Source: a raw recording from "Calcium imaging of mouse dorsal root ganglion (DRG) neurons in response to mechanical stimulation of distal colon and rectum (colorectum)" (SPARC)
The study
The authors remove the mouse colorectum with its spinal nerves and T12 to S1 DRGs, keep them alive in Krebs solution at 32–34°C, and stimulate the colorectum mechanically and then chemically to characterise its sensory neurons and map where they lie.

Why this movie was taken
It is one of many recordings made to catalogue which neurons in each ganglion respond to which stimulus; it was not chosen for what it shows. It films the L2 DRG of mouse 20200923 (saline group), widefield, still connected to the colorectum. VGLUT2 sensory neurons express GCaMP6f (brighter when calcium rises). The stimulus, read from the file name, is graded distension (steps from 15 to 60 mmHg); onset times are not recorded. Only a small share of a ganglion's neurons serve the colon. Left: fluorescence as deposited, reduced in size. Right: the same field aligned, each spot's rise over its baseline relative to its surroundings (black none, white 6%), lightly smoothed; it hides whole-field changes, and focus shifts, movement or debris can light it up. Rings or crescents there during tissue shifts are probably dust on the optics. The 175 frames are one in 7 of 1225, so brief events can be missed. No time stamps (complete recordings of this series last about 30 to 35 s); scale not recorded.

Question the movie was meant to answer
Does calcium change in any neurons of this ganglion during colorectal distension, and if so, which and when?

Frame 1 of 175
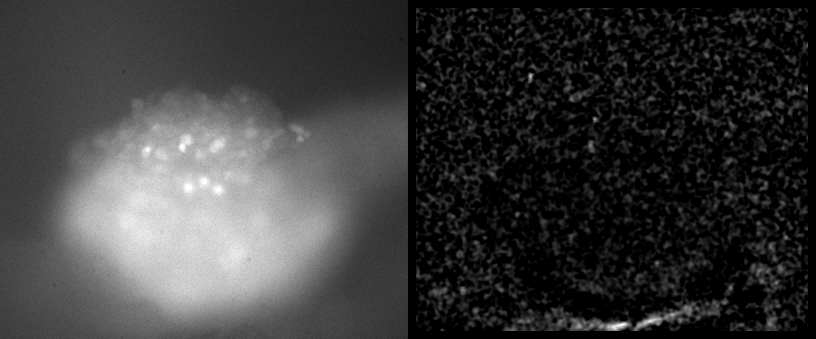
The L2 ganglion houses the cell bodies of sensory neurons whose axons split, one branch running out to the body, including a minority to the colorectum, and the other toward the spinal cord. When the colon wall stretches, mechanically gated channels in colonic endings depolarise them, and spikes travel up the nerve. From other work, spikes invading a soma open voltage-gated calcium channels, so GCaMP6f brightens within a fraction of a second and fades as calcium is pumped out. The graded distension therefore asks which of these somata receive colonic traffic, and at roughly what pressure.

At this moment the ganglion appears quiet. Rounded somata are resolved only on one cap of the dome, while the rest of the ganglion glows diffusely from out-of-focus cells, so responses there could be missed; the pale trunk leaving one side is probably the nerve or root. About ten somata are already bright, but none stands out in the map of rise over baseline, so their brightness reflects strong GCaMP6f expression or steadily high calcium, perhaps from injury, rather than a response. The only clear rise is a thin streak along the ganglion's far margin, which fits slight tissue movement better than firing.

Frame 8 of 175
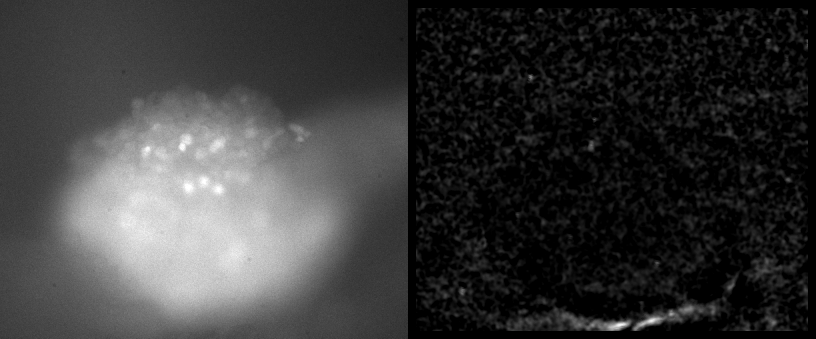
The ganglion stays quiet: no resolved soma develops a calcium rise over this interval, which is roughly 1.3 s if this recording has the usual length of the series. That is long enough for a GCaMP6f transient to climb visibly, so any colonic traffic reaching these cells is either absent or too sparse to detect. With onset times unknown, the colon may not yet be distended, or the pressure may still be below threshold for any colonic neurons in view.

One refinement to the earlier note: a faint, small patch in the map does sit at one of the bright somata near the middle of the cap. It was there from the start and does not grow, so it could be slightly raised calcium or a slight shift of a bright cell's edge, but not a new response. The streak at the far margin persists and follows the tissue's outline, still favouring slight displacement or defocus over firing.

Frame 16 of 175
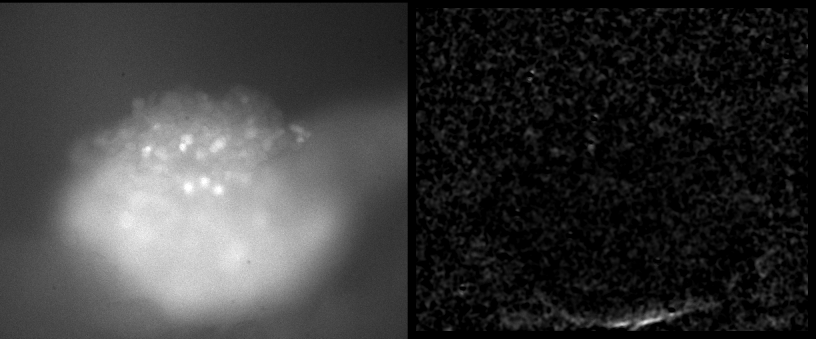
The ganglion is displaced for the first time, while its resolved sensory neurons remain at rest. The shift begins just after the last note and is nearly complete within about 0.4 s at the usual recording length; the tissue then holds its new position for over a second. Dust on the optics moves against the somata by roughly a quarter of a soma's width and a thin blank strip opens along the frame edge, so the deposited recording seems to have been steadied on tissue that really moved. A pull from the distending colon could do this, as could bath flow.

No soma gains more than about half a percent, close to the flicker, so if this is the first pressure step these cells do not answer it detectably. Colonic neurons may be few here, lie in the blurred depth, or need a higher pressure.

The faint patch on the bright cap soma breaks up with the shift, which favours movement or focus over raised calcium. The far-margin signal thins and its side spur fades for the same reason, and the faint new outline beyond the ganglion's edge, where no somata are visible, is probably displaced out-of-focus tissue.

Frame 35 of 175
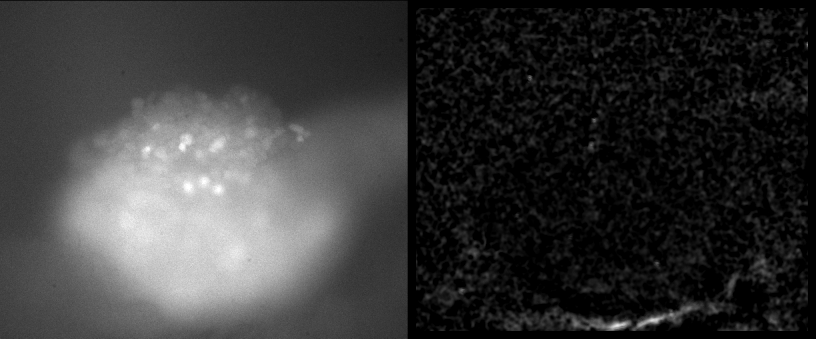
The ganglion holds its first displacement for most of this interval and then springs back, while its resolved sensory neurons stay at rest. The held state lasts about 4 to 5 s in all at the usual recording length. Within about 0.2 s the tissue then returns most of the way: the blank strip narrows, dust moves back relative to the somata, the far-margin signal strengthens and the side spur reappears beside a dark patch, much as before the shift. A rise next to a loss, following the outline and sparing the somata, fits release of a small pull, not neurons firing.

A nearly level hold with quick shifts at both ends looks like a force switched on and off. In earlier work with this kind of preparation, the colorectum was distended in steps of 15, 30, 45 and 60 mmHg lasting 5 s each (PMC6513768), so this could be the lowest step; pulsed bath flow could look the same.

The few specks among the bright somata are no stronger than the flicker. If the step was 15 mmHg, no low-threshold colonic neuron is evident among the cells in focus.

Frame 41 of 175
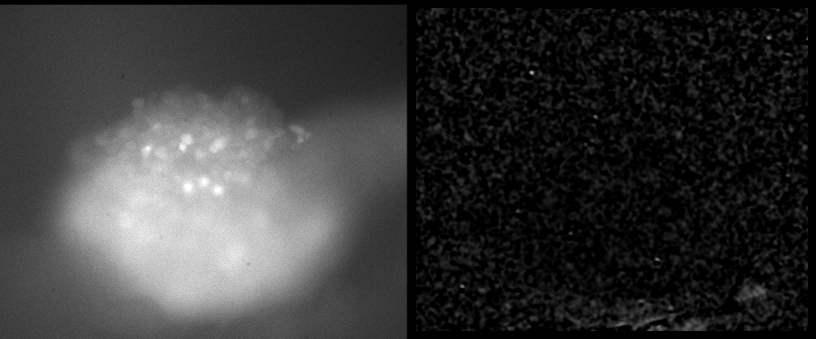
The ganglion is displaced a second time, further than before, while its resolved sensory neurons stay at rest. It rests for most of this interval; then, within about 0.2 to 0.4 s at the usual recording length, the far-margin signal weakens and mostly collapses, the side spur fades, and the formerly dark patch beside it lights up. This is far too fast and too tied to the outline for calcium clearing from cells. The blank strip reopens wider than in the first displacement, and dust specks shift relative to the somata by about one and a half times as much; the brightest pinpoints in the map coincide with such specks, so they are not neurons. The tissue moves mostly toward the cap, across the line of the visible trunk, so the pull need not come through that trunk.

The onset comes about 6 s after the first and after a rest of 1 to 2 s. A larger second pulse would suit a second, higher pressure step, though bath flow is not excluded.

The bright somata keep their brightness and none clearly rises in the map. If pressure did step up, calcium could still lag by a fraction of a second.

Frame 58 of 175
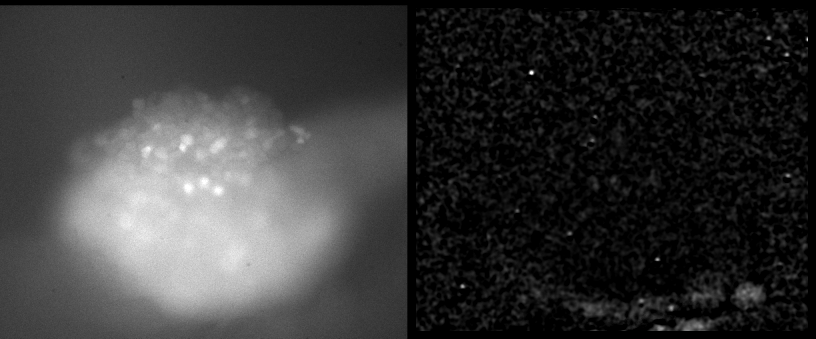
The ganglion is held in its second displaced position, and its resolved sensory neurons show no clear response. The margin signals spread within about half a second of the jolt, at the usual recording length, and then stay nearly level for more than 2 s, as they would if the tissue were pulled and held. The strongest patch, now rounder, could be mistaken for a cell, but it lies beyond the ganglion's edge where no soma is visible, so it is probably shifted, out-of-focus tissue.

The possible calcium lag raised in the last note is now largely ruled out: about 3 s is ample for GCaMP6f to report sustained firing. The central row of bright somata and a dimmer neighbour do sit roughly 1% higher than at rest, but they rose with the shift and have stayed level, and a small soma on the cap has dimmed by a similar amount. Gains and losses of equal size point to a small change of focus, not firing. If the pulse is a pressure step, the cells in focus either do not serve the colon, have higher thresholds, or fire too sparsely to detect. Neurons in the blurred depth remain untested.

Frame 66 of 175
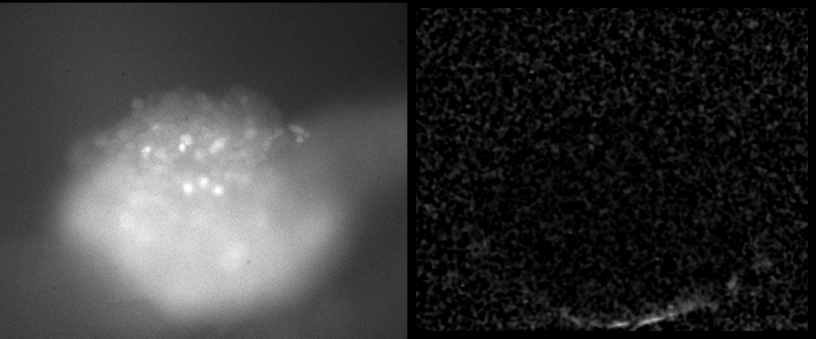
The ganglion slips back from its second displacement, and its resolved sensory neurons give no response to the release. It holds still for rather more than a second at the usual recording length. Then, mostly within about 0.2 s, the broad margin signals and the rounded patch fade together, and a thin streak like that of the opening frames returns along the far margin. The dust pinpoints fade at the same time and the blank strip narrows, so this is movement rather than calcium being cleared, and it supports reading the rounded patch as displaced tissue, not a cell.

This displacement lasted as long as the first, about 4 to 5 s, but was larger. Two pulses of equal length and growing size fit successive steps of graded distension, each 5 s long in earlier work of this kind (PMC6513768), better than accidental handling. Pulsed bath flow is not excluded, and the pressure itself was not recorded.

The bright somata keep their brightness; the slight gain of the central row fades as the tissue returns, as a focus change would.

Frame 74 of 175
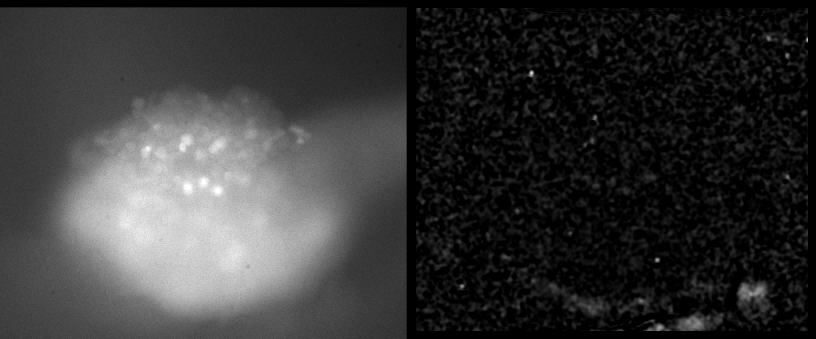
The ganglion is jolted a third time, further again, and its resolved sensory neurons still show no clear response. For more than a second, at the usual recording length, it rests near its earlier position, with the far-margin streak, side spur and adjoining dark patch seen before. Then, within about 0.2 s, the streak vanishes and the rounded patch lights up where the dark patch had been. The blank strip reopens wider than before, and a bright pinpoint appears where a dust speck had shaded the ganglion, confirming displacement and not firing.

The three onsets come about 6 s apart, with rests of 1 to 2 s, and each shift exceeds the one before. A rhythm of equal contractions or steady cycling flow would not obviously grow in this way, so rising distension steps are the better candidate, although no pressure trace confirms it.

The central row rises by about 1% in the same step as the jolt. A small cap soma dims by about 2% in that step, so focus is likelier than firing; any slower calcium response has not had time to develop.

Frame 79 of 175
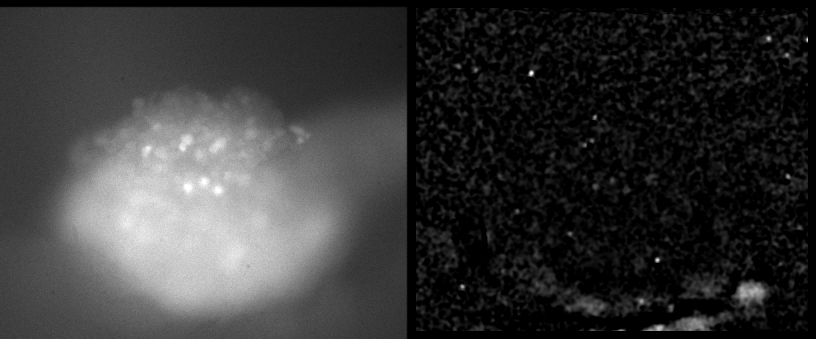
The ganglion is held in its third displacement, while its resolved sensory neurons show no convincing response. The bodily shift was already nearly complete at the last note; in the first 0.2 to 0.4 s of this interval, at the usual recording length, the patch beyond the ganglion's edge fills in. It then stays nearly level while fainter signals spread along the far margin and onto the flank away from the trunk. That repeats the sequence after the earlier jolts, a quick shift and then a broadening of the margin signals, so the tissue is probably being pulled the same way and then relaxing into place.

The somata have now had about another second to show any calcium response. The central row of bright somata and its dimmer neighbour stay a little over 1% above rest, somewhat more than in the second displacement, but they do not climb. A small level gain that scales with the shift fits focus better than firing, which would probably build as spikes accumulate. Sparse spikes, a later response, or activity in the blurred depth remain possible.

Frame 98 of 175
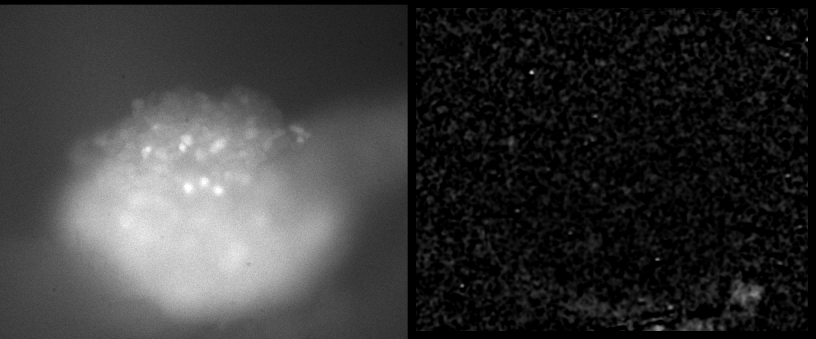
The ganglion begins to swing back from its third displacement, and its resolved sensory neurons still show no clear response. It holds the displaced position for between 3 and 4 s, at the usual recording length. Then, in about 0.2 s, the margin signals, the patch beyond the edge and the dust pinpoints all weaken together and the blank strip narrows. Calcium clearance would not dim dust, so this is tissue returning, and the remaining patch suggests the return is incomplete.

All three displacements lasted about 4 to 5 s, with quick shifts at each end, and each was larger than the last. That makes accidental handling unlikely and best fits a timed series of rising pressures, though pulsed flow is not ruled out.

The bright somata of the central row held their slight gain level through the plateau, with no build-up that would suggest sustained firing. A faint smudge appears on the cap's outer flank; it is near flicker level and coincides with the movement, so it is not yet an event.

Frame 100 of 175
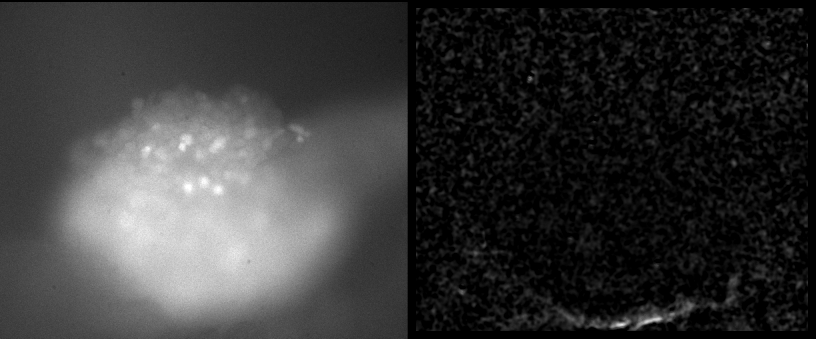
The ganglion finishes its return from the third displacement, and its resolved sensory neurons remain silent. Most of the remaining return happens in the first 0.2 s or so, at the usual recording length: the patch beyond the ganglion's edge shrinks back to the side spur, the thin far-margin streak reappears and the dust pinpoints all but vanish. Little changes after that, although the tissue stops slightly short of where it started, as soft tissue might after a stronger pull.

The slight gain of the central row disappears over the same frames, and the smudge on the cap's outer flank sinks toward flicker. Neither outlasts the movement, which favours a change of focus over calcium.

The three returns, like the three jolts, fall about 6 s apart, so the force is paced. If these are the first three steps of a four-step distension series, a fourth and larger jolt should follow within 1 to 2 s; its absence would weaken that idea.

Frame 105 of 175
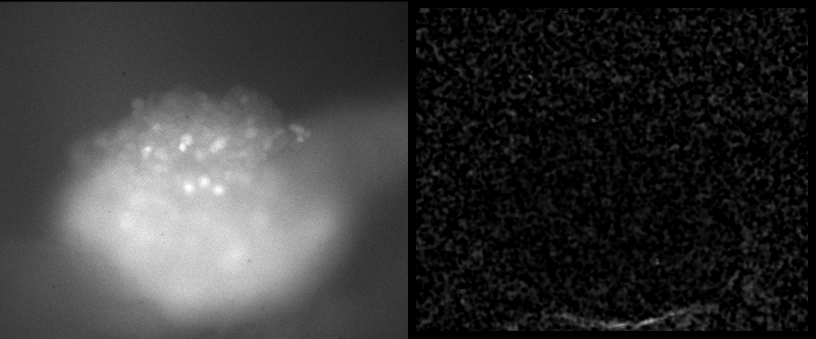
The ganglion rests after its third return, and its resolved sensory neurons stay silent. For about a second, at the usual recording length, it lies close to its earlier resting position: the blank strip stays narrow and dust on the optics keeps its place relative to the somata. In the last frame the far-margin streak thins and a faint glow appears beside the spur, but the tissue itself has not moved; the map is smoothed over time, so this need not be an event at this moment.

The central row and its dimmer neighbour lie at their resting level, with no delayed rise after the third release. Each earlier release was likewise followed by silence, so nothing suggests neurons that fire when a pull ends.

The rest is now about as long as the two before it. A timed force would therefore be due to return almost at once.

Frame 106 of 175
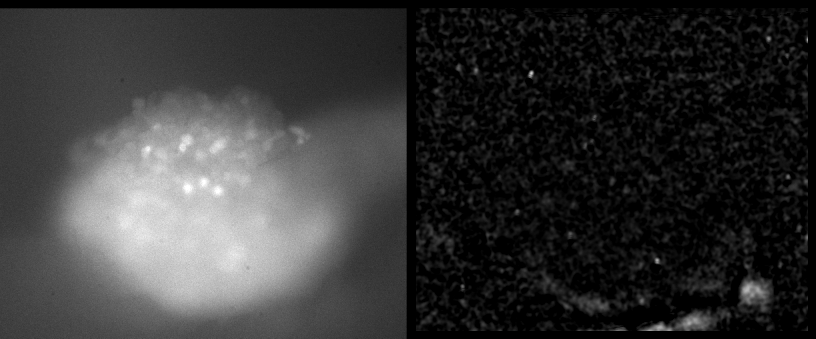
The ganglion is displaced a fourth time, while its resolved sensory neurons show no convincing calcium rise. Within a single step of about 0.2 s, at the usual recording length, the rounded patch fills in beyond the ganglion's edge, the far-margin streak gives way to broader signals, dust pinpoints light up and the blank strip reopens wider than in any earlier pulse.

Four jolts about 6 s apart, each larger than the last, match four rising pressure steps better than a body rhythm. An excised preparation has no heartbeat or breathing, and the large migrating contractions of isolated mouse colon come about 1 to 3 minutes apart (PMC4021129). In earlier work of this kind distension ran through 15, 30, 45 and 60 mmHg (PMC6513768), so this is probably the highest, clearly noxious pressure, though no pressure trace confirms it.

The central bright somata, their dimmer neighbour and one bright soma on the cap rise by 1 to 2% in the same step, while another cap soma dims by about 2%. A focus change is likelier than calcium, but 0.2 s is too short to exclude a response beginning; continued growth while the tissue holds still would favour firing.

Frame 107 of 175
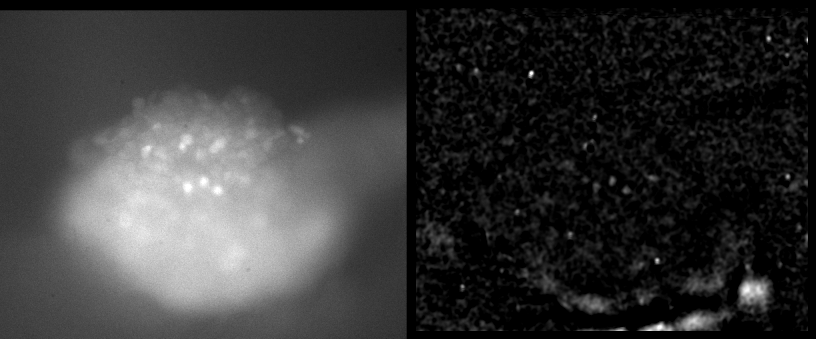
The ganglion is still moving into its fourth displacement, and several sensory neurons in the central row now show weak signals that could be an early calcium rise. Over this further 0.2 s or so, at the usual recording length, the margin signals and the patch beyond the edge strengthen and the blank strip widens.

The signals sit on the three bright somata of that row and on a dimmer neighbour, and have grown since the last frame to about 2%. However, the cells brighten together while the tissue is moving. The same cells rose in the earlier displacements, by about 0.5, 1 and 1.2%, so their gain follows how far the ganglion has been pulled. They also look crisper, whereas a small bright soma on the cap loses both brightness and sharpness. The pull therefore probably carries deeper cells toward the focal plane and shallower ones away from it. Shared weak firing graded with the same force would also scale with it; signals outlasting the shift in only some cells would favour calcium.

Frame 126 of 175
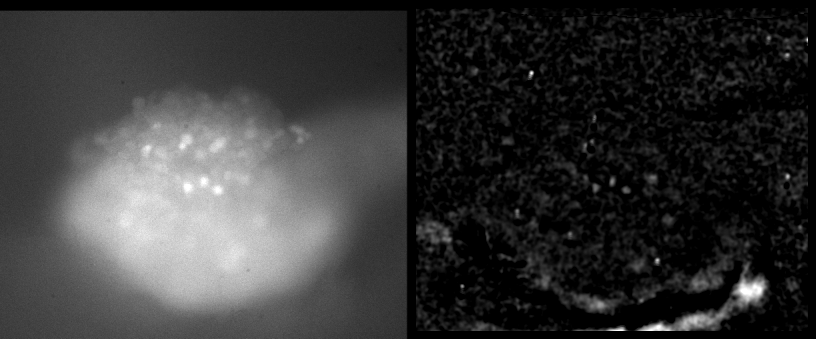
The ganglion is held in its fourth and largest displacement for about 3.5 s at the usual recording length, with no sensory neuron clearly responding. As in the earlier plateaus, the first shift is quick and the margin signals then spread slowly. The patch beyond the edge gradually joins the far-margin band, fitting tissue that creeps a little further under a steady force.

The weak signals on the central row and its dimmer neighbour persist near 2% and stay level. They neither climb, as sustained firing would probably make them, nor fade, as after a brief burst, and they stay below the quick 3% rise used to accept a response in earlier work (PMC6513768). Similar small plateaus in several cells, lasting as long as the displacement, favour a focus change; weak, steady shared firing is less likely but not excluded. A faint round smudge on the flank toward the trunk strengthens only in the last two frames, and one of similar strength appeared there during the third displacement, so it is not a clear event.

Earlier displacements lasted 4 to 5 s, so a return is due within about a second. Soma signals that vanish with it would point to movement; a slower fade would favour calcium.

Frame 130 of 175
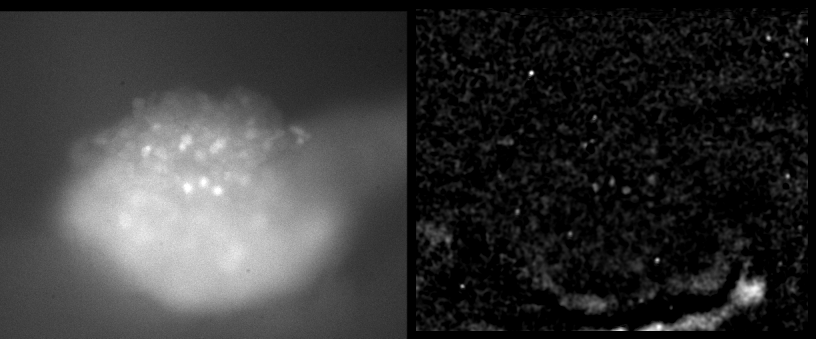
The ganglion is still held at its fourth displacement, and its sensory neurons show nothing new. For about 0.8 s at the usual recording length the blank strip and the dust keep their displaced positions. The patch beyond the edge looks slightly weaker in the last frame, but the tissue has not moved, and the time-smoothed map cannot date so small a change to one frame. The hold has now lasted 4 to 5 s, as long as each of the others, so release should be imminent if the force is a timed pressure step.

The slight gains of the central row and its dimmer neighbour persist at roughly 2%, with no climb or decline that a change in firing would produce. The test set in the last note, whether they vanish with the tissue's return or outlast it, is still to come. The smudge on the flank toward the trunk fades toward its earlier level within a few frames without growing, so it gives no convincing evidence of firing.

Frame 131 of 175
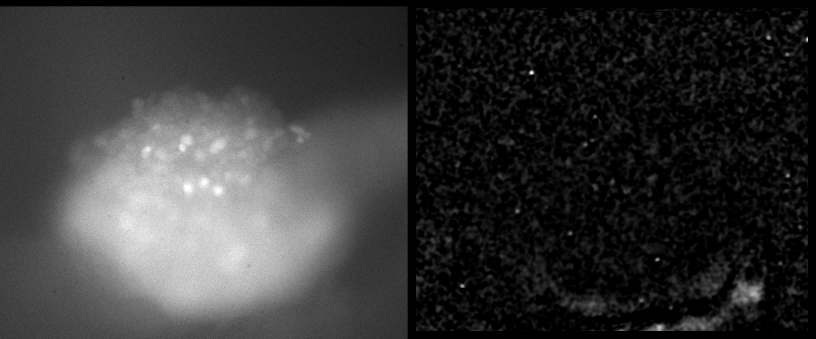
The ganglion now returns from its fourth displacement, and the weak signals on its central sensory neurons fall with it. In one step of about 0.2 s, at the usual recording length, it comes nearly halfway back: the patch beyond the ganglion's edge and the far-margin band both dim strongly, and the blank strip narrows.

The signals on the central row and its dimmer neighbour, level throughout the hold, drop by roughly a third to a half in this same step, much as the displacement does. The test set earlier therefore favours movement: somatic calcium after sustained firing would not be expected to fall in several cells together in proportion to the tissue's position. In a second recording of this ganglion focused deeper, with similar timed shifts, the same three bright somata dim and blur instead of brightening. A calcium response should not reverse with the focal plane, so their gain here is best explained by focus. The dimmer neighbour does not reverse there and is less firmly settled.

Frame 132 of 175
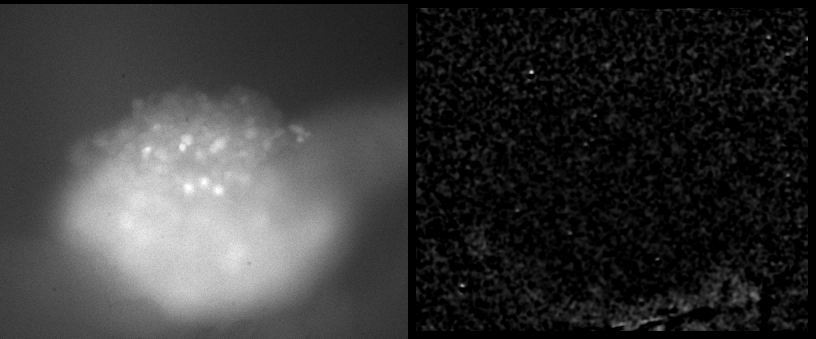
The ganglion comes most of the way back from its fourth displacement, and the central row of sensory neurons loses nearly all of its weak signals. In this step of about 0.2 s, at the usual recording length, the patch beyond the ganglion's edge shrinks to a faint glow, a thin far-margin streak starts to re-form beside a dark line, the dust pinpoints dim and the blank strip narrows further. A broad haze along the margin shows the tissue is not fully back.

The three bright somata sink into the flicker and their dimmer neighbour nearly does, while the cells themselves stay bright. Their signals appeared, held and vanished with the displacement, and none clearly outlasts it, so a change of focus is the likeliest cause. GCaMP6f can clear a weak rise within a few tenths of a second, so slight force-locked firing is not strictly excluded, least of all in the neighbour, but no distension response has been identified in these cells.

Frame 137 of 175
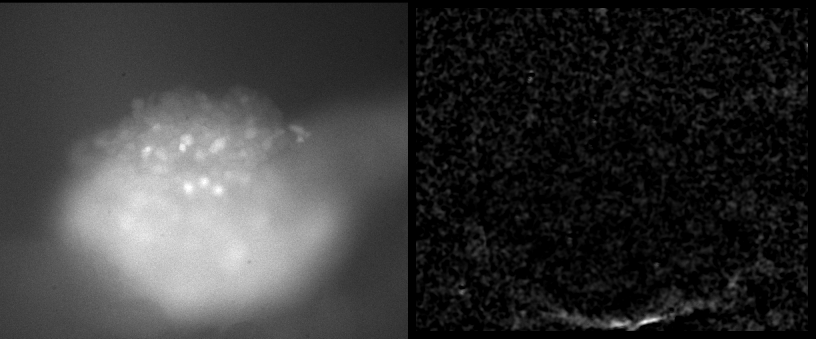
The ganglion settles back toward its resting position after the fourth displacement, and its resolved sensory neurons are silent. Most of the remaining return takes 0.2 to 0.4 s at the usual recording length: the haze along the margin thins, the far-margin streak sharpens and the side spur re-forms. Over the rest of the second the tissue creeps only slightly further and stays a little short of where it began. The same resting pattern has now followed all four displacements, so the tissue appears to recoil elastically, with a slower remainder, once the force is released.

The central row and its dimmer neighbour stay at flicker level in the map while keeping their brightness. Nothing lingers and no new rise follows release, which further favours a focus change over calcium and gives no sign of an off-response in these cells.

If the four growing pulses are the four pressures of the graded series, the series is now complete. A fifth jolt within about half a second would instead point to a continuing rhythm.

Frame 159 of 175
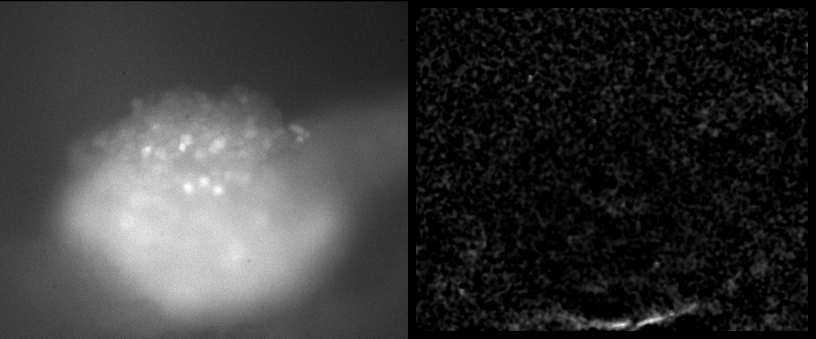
The ganglion stays at rest, and no fifth jolt comes. For about 4 s at the usual recording length, the far-margin streak and small side spur persist with only minor fluctuations, no patch forms beyond the edge, and the tissue creeps only slightly closer to its starting position. Earlier rests lasted only 1 to 2 s, so continuously cycling perfusion or a steady contraction rhythm is now less likely. Four holds of equal length and growing size followed by a pause fit a finite graded series, most likely the 15, 30, 45 and 60 mmHg distension steps of the protocol pulling on the attached tissue.

The resolved sensory neurons remain silent: the bright somata hold their brightness, and no delayed rise or after-discharge follows the fourth release. Faint specks around the central row appear only in the last frame, near flicker level, so they are not yet an event. If the jolts were distensions, these cells either do not serve the colon or respond too weakly to detect.

